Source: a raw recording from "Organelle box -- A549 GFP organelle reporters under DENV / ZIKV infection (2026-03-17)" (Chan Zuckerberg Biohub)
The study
Live A549 human lung adenocarcinoma cells, each well carrying one GFP-tagged organelle marker, were imaged in 3D every 6 hours on a spinning-disk confocal, either uninfected (two wells) or infected with dengue or Zika virus.

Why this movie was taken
It is one of 9 fields of the dengue-infected well C5 with the G3BP1 marker, in a collection comparing organelle markers across conditions; nobody chose it for what it shows. Left: GFP-G3BP1 (a marker for stress granules), a maximum projection that may not span the cells' whole depth, gamma 0.7, brightest parts can saturate. Right: label-free phase, reconstructed from brightfield, one plane. No channel reports which cells are infected. Five frames at 0, 6, 12, 18 and 24 h after the first frame; filming began an unspecified few hours after virus was added, dose not given. 0.353 µm per pixel. No correction for bleaching, drift or focus; cells can move, divide or detach unseen between frames. Fields of one well may overlap and are not independent replicates.

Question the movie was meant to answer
Do the distribution and brightness of GFP-G3BP1, and the number and shape of the cells, change over 24 h in a dengue-exposed well, and how does this compare with the uninfected and Zika wells?

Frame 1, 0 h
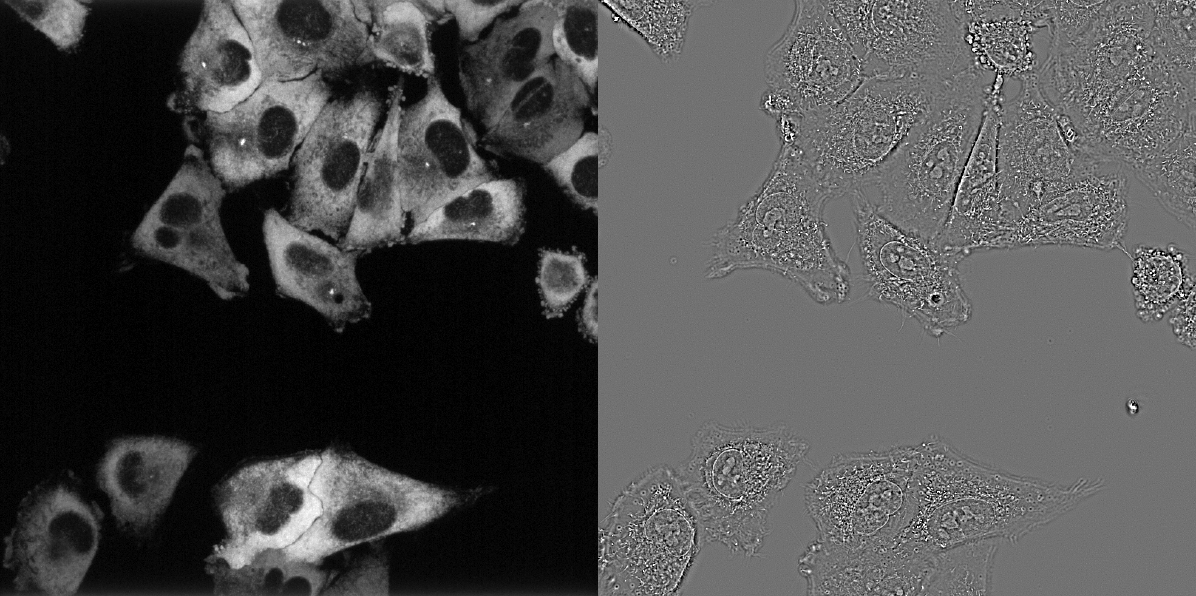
These A549 lung epithelial cells are keeping G3BP1 almost entirely dispersed in the cytoplasm, as expected when translation is not broadly arrested. G3BP1 binds RNA. When stress kinases, including the double-stranded-RNA sensor PKR, phosphorylate eIF2α and ribosomes run off their mRNAs, the freed mRNA drives G3BP1 to condense into stress granules, usually many per cell. Dengue virus copies its RNA inside ER-derived membrane pockets, which can hide it from such sensors. In other work, flaviviruses often blunt granule assembly, and dengue's noncoding subgenomic RNA can bind G3BP1. The movie therefore tests whether G3BP1 condenses, stays diffuse or changes in level, and whether the cells survive.

At this first time point, GFP-G3BP1 fills the cytoplasm and is largely kept out of the nuclei, with brightness varying between neighbours, probably from unequal expression or cell thickness. Several cells carry one or two compact bright foci, too few to resemble a typical stress-granule response; they could be small condensates or tag aggregates. Most cells are spread and adherent in loose islands, some with pointed protrusions, while a few are compact with knobbly edges and could be stressed, dividing or poorly attached. Nothing here identifies infected cells, and without a pre-virus frame this is not a true baseline.

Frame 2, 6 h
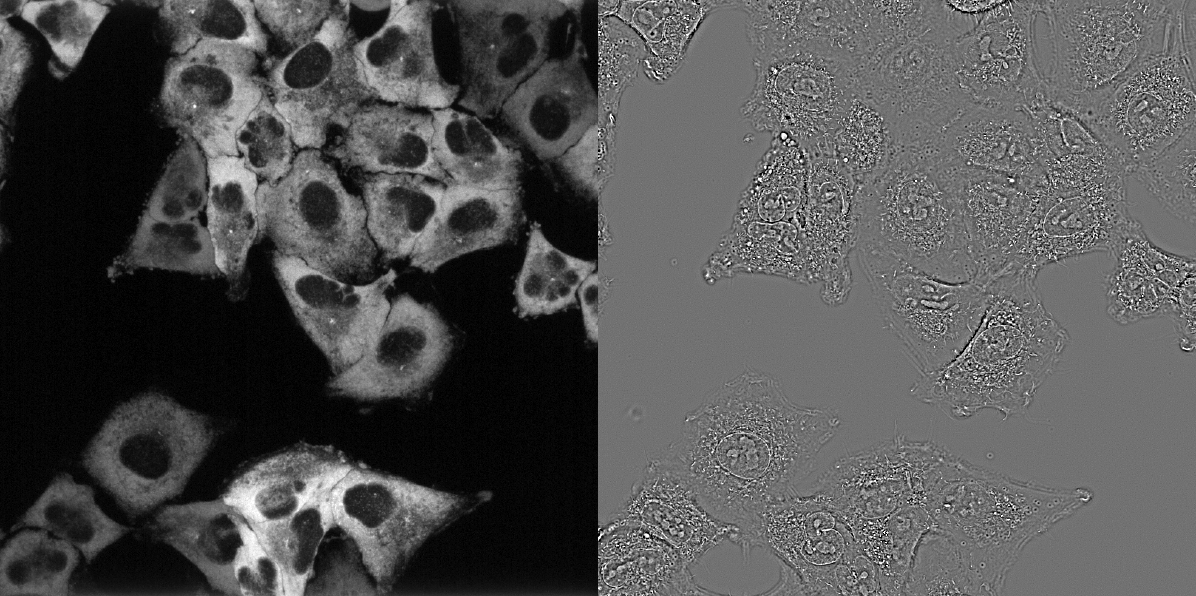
The cells still show no broad stress-granule response. GFP-G3BP1 remains dispersed through the cytoplasm at broadly similar brightness, with no shower of granules in any cell, so there is no sign here of mass release of mRNA from ribosomes. This could mean dengue is hidden or suppressing assembly, or that few cells are infected. Several cells again carry just one or two foci, often beside the nucleus. Uninfected wells show the same sparse foci, so they are probably a standing feature of this cell line, such as a small aggregate or juxtanuclear body, rather than acute stress granules. Individual foci cannot be followed across 6 h.

The population looks viable and motile: the islands have rearranged, more cells occupy the field, and a compact, knobbly cell near the edge has probably spread out. Unseen division and immigration could both contribute. Several G3BP1-excluding nuclei are now lobed or apparently split into pieces, probably from imperfect mitosis. Irregular nuclei were already present at 0 h and are also common in the uninfected wells, so they need no viral explanation.

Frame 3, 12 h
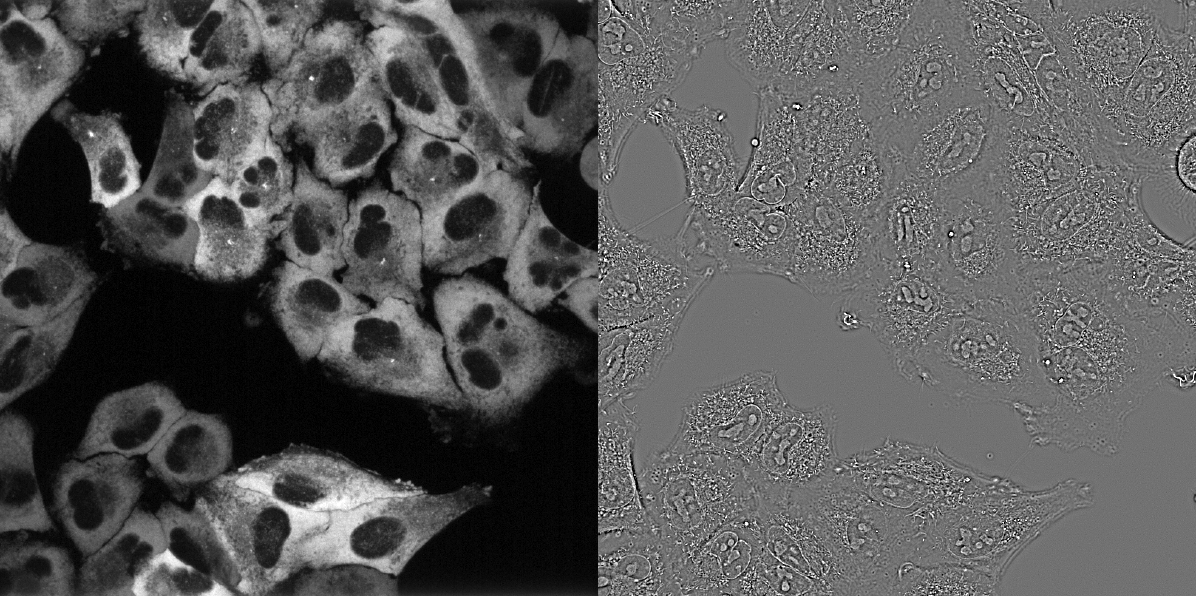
The cells are still growing and migrating without a stress-granule response. GFP-G3BP1 stays diffuse in the cytoplasm at similar brightness, so nothing here suggests widespread release of mRNA from ribosomes, though translation is not measured directly.

The sparse foci persist at one or two per cell, and several lie beside the nucleus in a zone where diffuse G3BP1 is dimmer. That zone is probably the crowded centrosome-Golgi region, which would fit a small pericentrosomal aggregate better than stress granules scattered through the cytoplasm.

The islands have advanced into open space, with a thin lamella at one margin. A pair of neighbours now sits near where a single large cell lay at 6 h, probably its daughters, though the division was unseen. One cell holds two large nuclei and a small one within continuous cytoplasm, suggesting failed cytokinesis with a micronucleus. A rounded cell at the field edge could be mitotic or detaching; there is no widespread cell loss.

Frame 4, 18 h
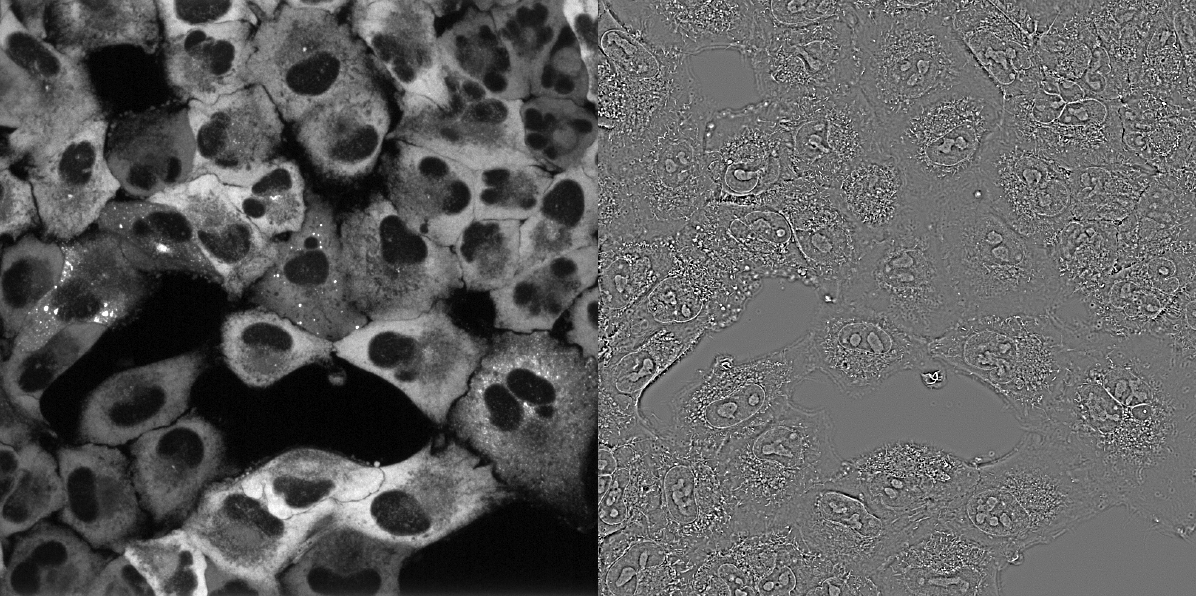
A minority of cells now condense G3BP1 into many foci, the first departure from the one-or-two-spot pattern, and they do it in several forms. One cell scatters compact round dots through a dimmer cytoplasm; another has larger, irregular bright clusters; a dim cell beside it carries one compact mass next to its nucleus. The cell with two large nuclei and a micronucleus, recognisable from 12 h when its G3BP1 was diffuse, has spread and now holds many fine puncta, densest around its nuclei. Most neighbours remain diffuse, so this is a cell-by-cell response, not a well-wide shock.

Viral double-stranded RNA could produce this by two routes. Through PKR it stalls translation and builds stress granules, typically larger and irregular. Through RNase L, which dengue often activates in A549 cells (PMC8177694), it cuts up mRNA and yields small, spherical G3BP1-containing bodies that are not true stress granules (PMC11234502). The round dots fit the second route at least as well, but shape alone cannot decide. Uninfected fields at 18 h show no comparable rise in clustered foci, although an isolated granular cell appears in some of them at 6 or 12 h. One such cell is therefore no proof of infection; several at once are more suggestive.

The islands have meanwhile advanced and joined across part of the gap, with no widespread cell loss, so granule formation is not accompanied by mass death.

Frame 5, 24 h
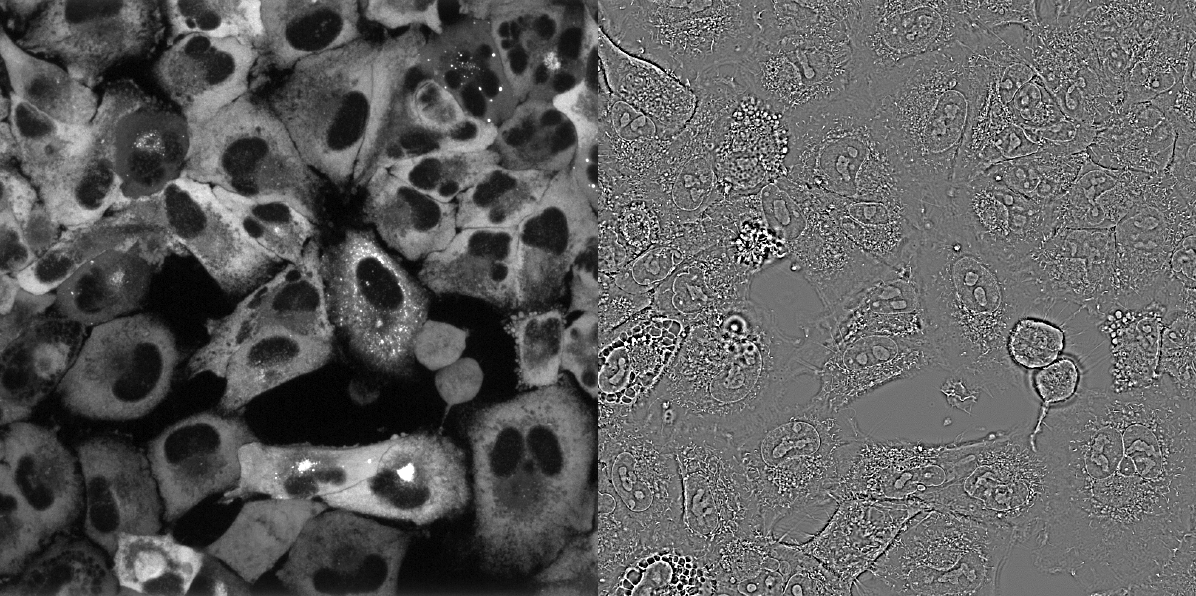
G3BP1 condensation is now changing in both directions from cell to cell. The binucleate cell with the micronucleus has lost nearly all its fine puncta and its G3BP1 is diffuse again, so its foci were reversible, unlike fixed aggregates. In other work, cells infected with the related hepatitis C virus cycle stress granules as eIF2α is phosphorylated and dephosphorylated (PMC4996823), though dengue-infected Huh7 cells showed none (PMC5225315). Meanwhile a cell beside the gap holds many small puncta, and a dim one in the upper island has scattered round dots. Two neighbours, probably among the bright cells that were diffuse at 18 h, now each carry a dense mass beside the nucleus, and several dimmer cells have a looser juxtanuclear cluster. Similar masses recur in another field of this dengue well but not in the uninfected fields examined. They are therefore a repeated outcome in this well, perhaps coalesced granules, aggregates, or G3BP1 gathered near viral replication membranes.

Cell damage is also appearing. A dim cell that was diffuse at 18 h is now coarse-grained in phase and has G3BP1 puncta clustered beside its nucleus, so condensation and damage coincide there. Two cells have become honeycombed with vacuoles, as in the other dengue field and unlike the uninfected ones. Two touching round cells, one with a trailing fibre, have G3BP1 spread evenly with no excluded nucleus, as expected around mitosis; they are probably new daughters, though detaching cells remain possible. Most neighbours remain spread and diffuse, so there is no mass death. The contrast with uninfected wells favours a dengue effect, but infection is not marked in any cell.

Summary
G3BP1 binds RNA and stays dispersed while ribosomes hold mRNA; when stress kinases phosphorylate eIF2α, ribosomes run off and the freed mRNA condenses G3BP1 into stress granules. Dengue can trigger this through double-stranded RNA and PKR, or blunt it, and in A549 cells it often activates RNase L (PMC8177694), which yields small round G3BP1 bodies instead (PMC11234502). From 0 to 12 h, the cells kept GFP-G3BP1 diffuse in the cytoplasm, with one or two foci in some cells, while the islands grew and spread. At 18 h, a minority of cells held condensed G3BP1: round scattered dots, irregular clusters, a juxtanuclear mass, or fine puncta around the nuclei of a binucleate cell. By 24 h, that binucleate cell was almost diffuse again, other cells were granular, and two neighbours carried dense masses beside their nuclei. Two cells were honeycombed with vacuoles, one granular cell was coarse in phase, and two were round, probably around division. Most cells remained spread, so the response was patchy and late, without mass death. Neither translation nor infection was measured.

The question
Largely yes for distribution, within the few fields compared. Clustered G3BP1 foci stayed low to 12 h here, then rose to about 60 at 18 h and 115 at 24 h. A second dengue field rose similarly (about 90 and 140), and a Zika field rose earlier and higher (about 75 at 12 h, 300 at 24 h). Three uninfected fields from two wells ended at about 3 to 16, although single granular cells appeared in two of them at 6 or 12 h. Dense juxtanuclear masses and honeycomb vacuoles at 24 h were seen in both dengue fields and none of the uninfected ones. Diffuse brightness fell about 12% here and about 15% in the other infected fields, but uninfected fields ranged from an 11% rise to a 12% fall, so brightness shows no clear infection effect. Cell-covered area doubled from 39 to 77% by 18 h and then levelled off; uninfected fields also grew strongly, so growth was not visibly blocked. One-or-two-spot cells and lobed nuclei occur in every condition. This favours virus-linked condensation, but fields of one well are not independent, there is one dengue and one Zika well, and infected cells are not marked.

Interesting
1. The binucleate cell gained many puncta by 18 h and lost nearly all by 24 h. This suggests reversible condensation, perhaps a cycling stress response. I am fairly confident of its identity and the loss, but not of the cause. Imaging every few minutes in 3D, then staining for dsRNA, phospho-eIF2α and TIA1, would test it; TIA1 is not enriched in RNase L bodies, so it would separate them from stress granules.

2. Two neighbours, probably among the bright cells that were diffuse at 18 h, both held a dense juxtanuclear G3BP1 mass at 24 h. Such masses recur in another field of the dengue well and not in the uninfected fields, so a repeated infection-linked state is more likely than a quirk of two sisters. Whether they are aggregates, coalesced granules, or G3BP1 at the centrosome or viral membranes is open. Photobleaching recovery, cycloheximide, and centrosome, dsRNA and NS3 staining would help.

3. Condensation and cell damage coincide in one dim cell: it was diffuse at 18 h, then coarse-grained with juxtanuclear puncta at 24 h, while two other cells became honeycombed with vacuoles. Confidence in the coincidence is moderate, and which came first is unseen. Denser imaging with an ER marker and a viability dye would give the order and show whether the vacuoles are swollen ER.

